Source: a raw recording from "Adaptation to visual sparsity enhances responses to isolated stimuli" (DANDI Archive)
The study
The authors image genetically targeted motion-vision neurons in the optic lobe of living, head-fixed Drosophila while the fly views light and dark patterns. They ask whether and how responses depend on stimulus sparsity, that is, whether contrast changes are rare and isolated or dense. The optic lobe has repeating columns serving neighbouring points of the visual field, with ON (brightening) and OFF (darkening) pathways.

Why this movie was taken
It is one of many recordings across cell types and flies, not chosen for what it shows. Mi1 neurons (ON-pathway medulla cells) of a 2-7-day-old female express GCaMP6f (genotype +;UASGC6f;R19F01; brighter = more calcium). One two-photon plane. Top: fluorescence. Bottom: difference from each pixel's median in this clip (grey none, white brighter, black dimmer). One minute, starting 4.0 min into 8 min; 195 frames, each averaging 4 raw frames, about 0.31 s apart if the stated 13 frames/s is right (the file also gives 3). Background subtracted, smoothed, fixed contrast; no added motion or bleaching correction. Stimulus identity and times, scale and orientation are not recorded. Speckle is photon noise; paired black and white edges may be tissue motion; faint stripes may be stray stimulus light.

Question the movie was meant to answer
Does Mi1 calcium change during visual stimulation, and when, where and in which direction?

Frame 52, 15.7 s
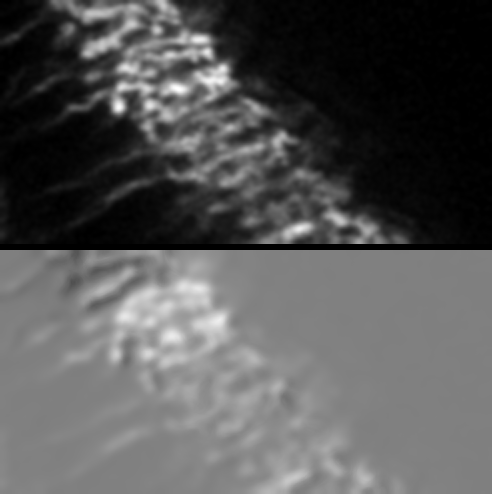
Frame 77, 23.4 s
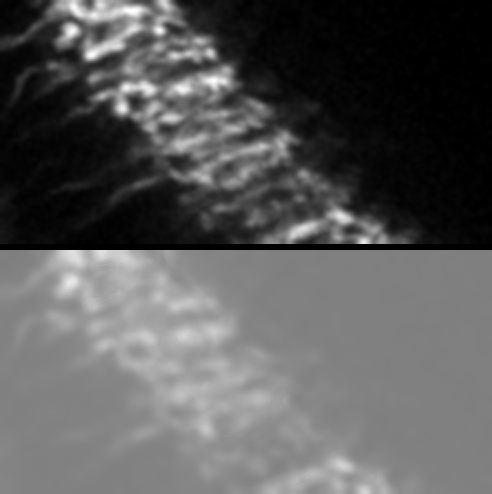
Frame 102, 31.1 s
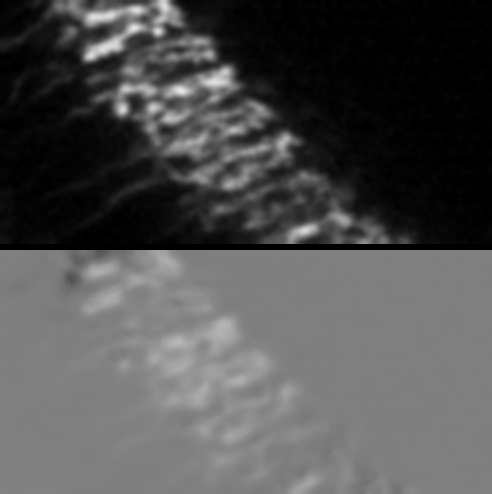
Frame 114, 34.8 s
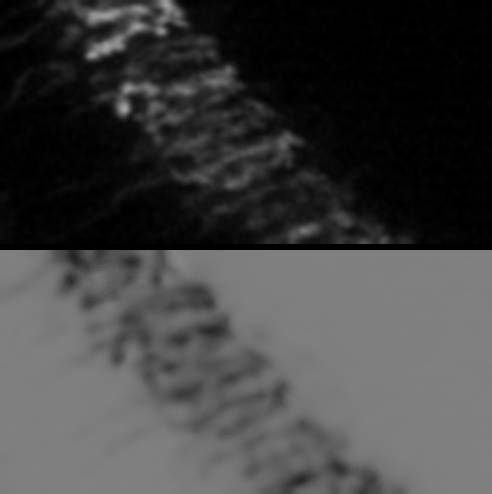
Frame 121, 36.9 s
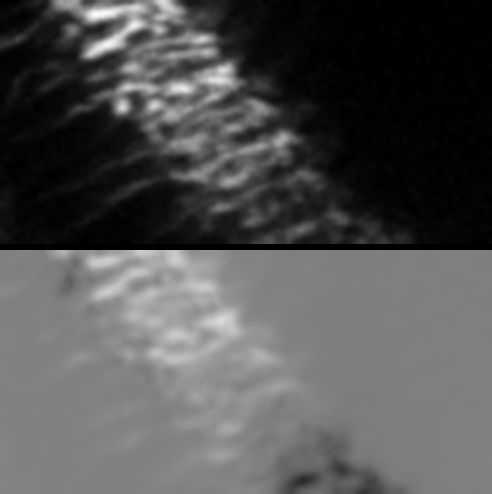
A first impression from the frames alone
Dense wave trains ride on raised calcium, while isolated waves start from a low floor. Waves at 36.6-41 s repeat about every 0.6-1.5 s with shallow dips. Waves at 44.0 and 46.8 s start nearly 3 s apart, and the array drains well below median between them. The isolated wave at 44.3-44.6 s swings strands from deeply below to strongly above median. Inference: these could be dense and sparse versions of moving contrast, with Mi1 or GCaMP6f giving a larger step per event when events are rare and a raised, compressed signal when they are dense. This bears directly on the study's sparsity question, but stimulus identity is unknown.

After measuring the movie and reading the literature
Closely spaced visual waves pile up calcium signal
In one minute from one fly, Mi1 activity waves about a second apart ride on a high calcium signal while most widely spaced ones start from a low one, which is largely what a slowly decaying, possibly compressive, calcium signal would give; isolated waves were not reliably larger once decay was removed.

The decisive tests cannot be run here: no stimulus log, no faster indicator, no raw frames, one minute from one fly. What follows concerns 12 distinct waves in three episodes, only 4 of them after a gap over 2.5 s.

Mi1 neurons carry brightening signals, one cell per visual column, so a feature moving across the view should send a calcium wave along the array. Six of eight measured onsets do travel in order, taking 0.64-1.0 s over 20 bins; two are near-synchronous. At 15-19 s and 36.6-41 s waves come mostly 0.9 s apart and the signal stays high. At 44-49 s there are three, starting from about 0.4-0.5 of median; the third reaches half the array. The first reader's description is right, with a missed third wave. Bouts recur about every 7 s, marginally above surrogates, and direction changes between them. Differing feature density is a plausible but unverified reading.

Does Mi1 respond more when events are rare? Across 14 wave clusters (two of them probably splits), step size follows interval (rho 0.78) and starting floor (-0.86). Fluorescence decays over 0.43-0.96 s, so close waves start high. After removing that decay, drive is unrelated to interval (0.07); over all 283 fast rises it is -0.15 to 0.04, where simulated adaptation gives 0.51. The 47 s wave is small despite a low floor, and the 40 s wave in a train is large. Peak height falls slightly with interval (-0.20), as simulated summation or saturation predicts and adaptation does not.

Several results went the other way. Step-floor correlation (-0.71) is stronger than surrogates or linear summation give (-0.48) and lies near simulated adaptation (-0.73) and saturation (-0.82), so linear summation alone does not suffice. Bin-level drive within moving episodes rises weakly with interval (0.16-0.37), depending on the assumed decay, though bins are not independent. A modest gain change is not excluded.

Processing matters: averaging four raw frames flattens dips at 0.62 s spacing and so exaggerates 'shallow' trains; it cannot create the ordered delays or the low floor before 44 s. Normalising to the clip median sets where 'above' and 'below' lie. The excerpt may be unrepresentative.

None of four other movies has a matching train. The source abstract reports large sparsity-dependent changes, but the paper was not available. The nearest paper opened (PMC11450186) treats luminance gain, not event spacing. The sight is real; the gain interpretation is not established.

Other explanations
(a) True interval-dependent Mi1 gain, added to summation: about 15%. For: bin-level residual in moving episodes; step-floor rho -0.71 matches simulated adaptation (-0.73). Against: wave-level drive unrelated to interval (14 clusters, 12 distinct waves); peak-interval has the wrong sign; of 4 waves after long gaps, drives are 0.49-0.64, 0.77, 0.88 and 0.43, spanning the dense range 0.47-0.88.

(b) Indicator or calcium compression near a ceiling: about 40% as a contributor. For: step-floor rho between linear and saturating simulations. Against: the 40 s peak (1.98) exceeds the isolated 44 s peak (1.70).

(c) Episodes or single features differ in contrast, polarity or luminance, not just density: about 30% as a contributor. For: waves at 44 and 47 s differ twofold in step from like floors. Untestable without a log.

(d) Irregular or natural scene motion, spacing accidental: about 20%. For: uneven spacing and size. The 7 s recurrence that argues against it is marginal.

(e) Tissue motion or stray light as the whole cause: under 3%. Dark-corner signal correlates 0.75 with the array and horizontal shift 0.43, but these do not predict ordered delays in six of eight onsets.

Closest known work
Nearest in subject: source paper of DANDI 001205 (no PMC id found; abstract only). Same: sparse versus dense responses of early visual neurons. Differs: known stimuli and polarity; here density is inferred.

Nearest opened: PMC11450186 (passages). Same: rapid gain control in fly medulla neurons. Differs: luminance gain in Tm1/Tm9, not event spacing in Mi1.

PMC8371135 (opened at passages). Same: fly motion-pathway inputs. Differs: contrast opponency in T5 inputs; passages read do not treat sparse against dense trains.

PMC2628722 (not opened, abstract). Same: adaptation in seconds to repeated naturalistic contrast in the fly eye. Differs: photoreceptors and LMCs.

PMC10752861 (not opened, abstract): a model of divisive normalisation in fly vision.

Left as new: only this clip's wave-by-wave description. That slow indicators sum close events is established knowledge, not from a paper opened here.

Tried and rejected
Raw step against interval: rho 0.52 (24 bins) or 0.59 (20 bins), but phase-randomised surrogates average 0.56 and the partial correlation at fixed floor is 0.06; rejected as evidence of gain change. Surrogates did not reproduce step-floor (-0.71 against -0.41), so they are not a full null. Stray light as a stimulus record: corner stripes drift continuously like scan or electrical pattern; no usable trace. Flashes about 2 s apart: level in rec_16123751 (4.54, 4.11, 4.25, 3.82, 4.31, 4.54, 4.21), falling in rec_16123868 (3.72 to 2.09), so 1 of 2 shows decline. Step-interval in other movies: rho 0.08, 0.04, 0.31, 0.39, from mixed events. rec_16123797 had no comparable moving train.

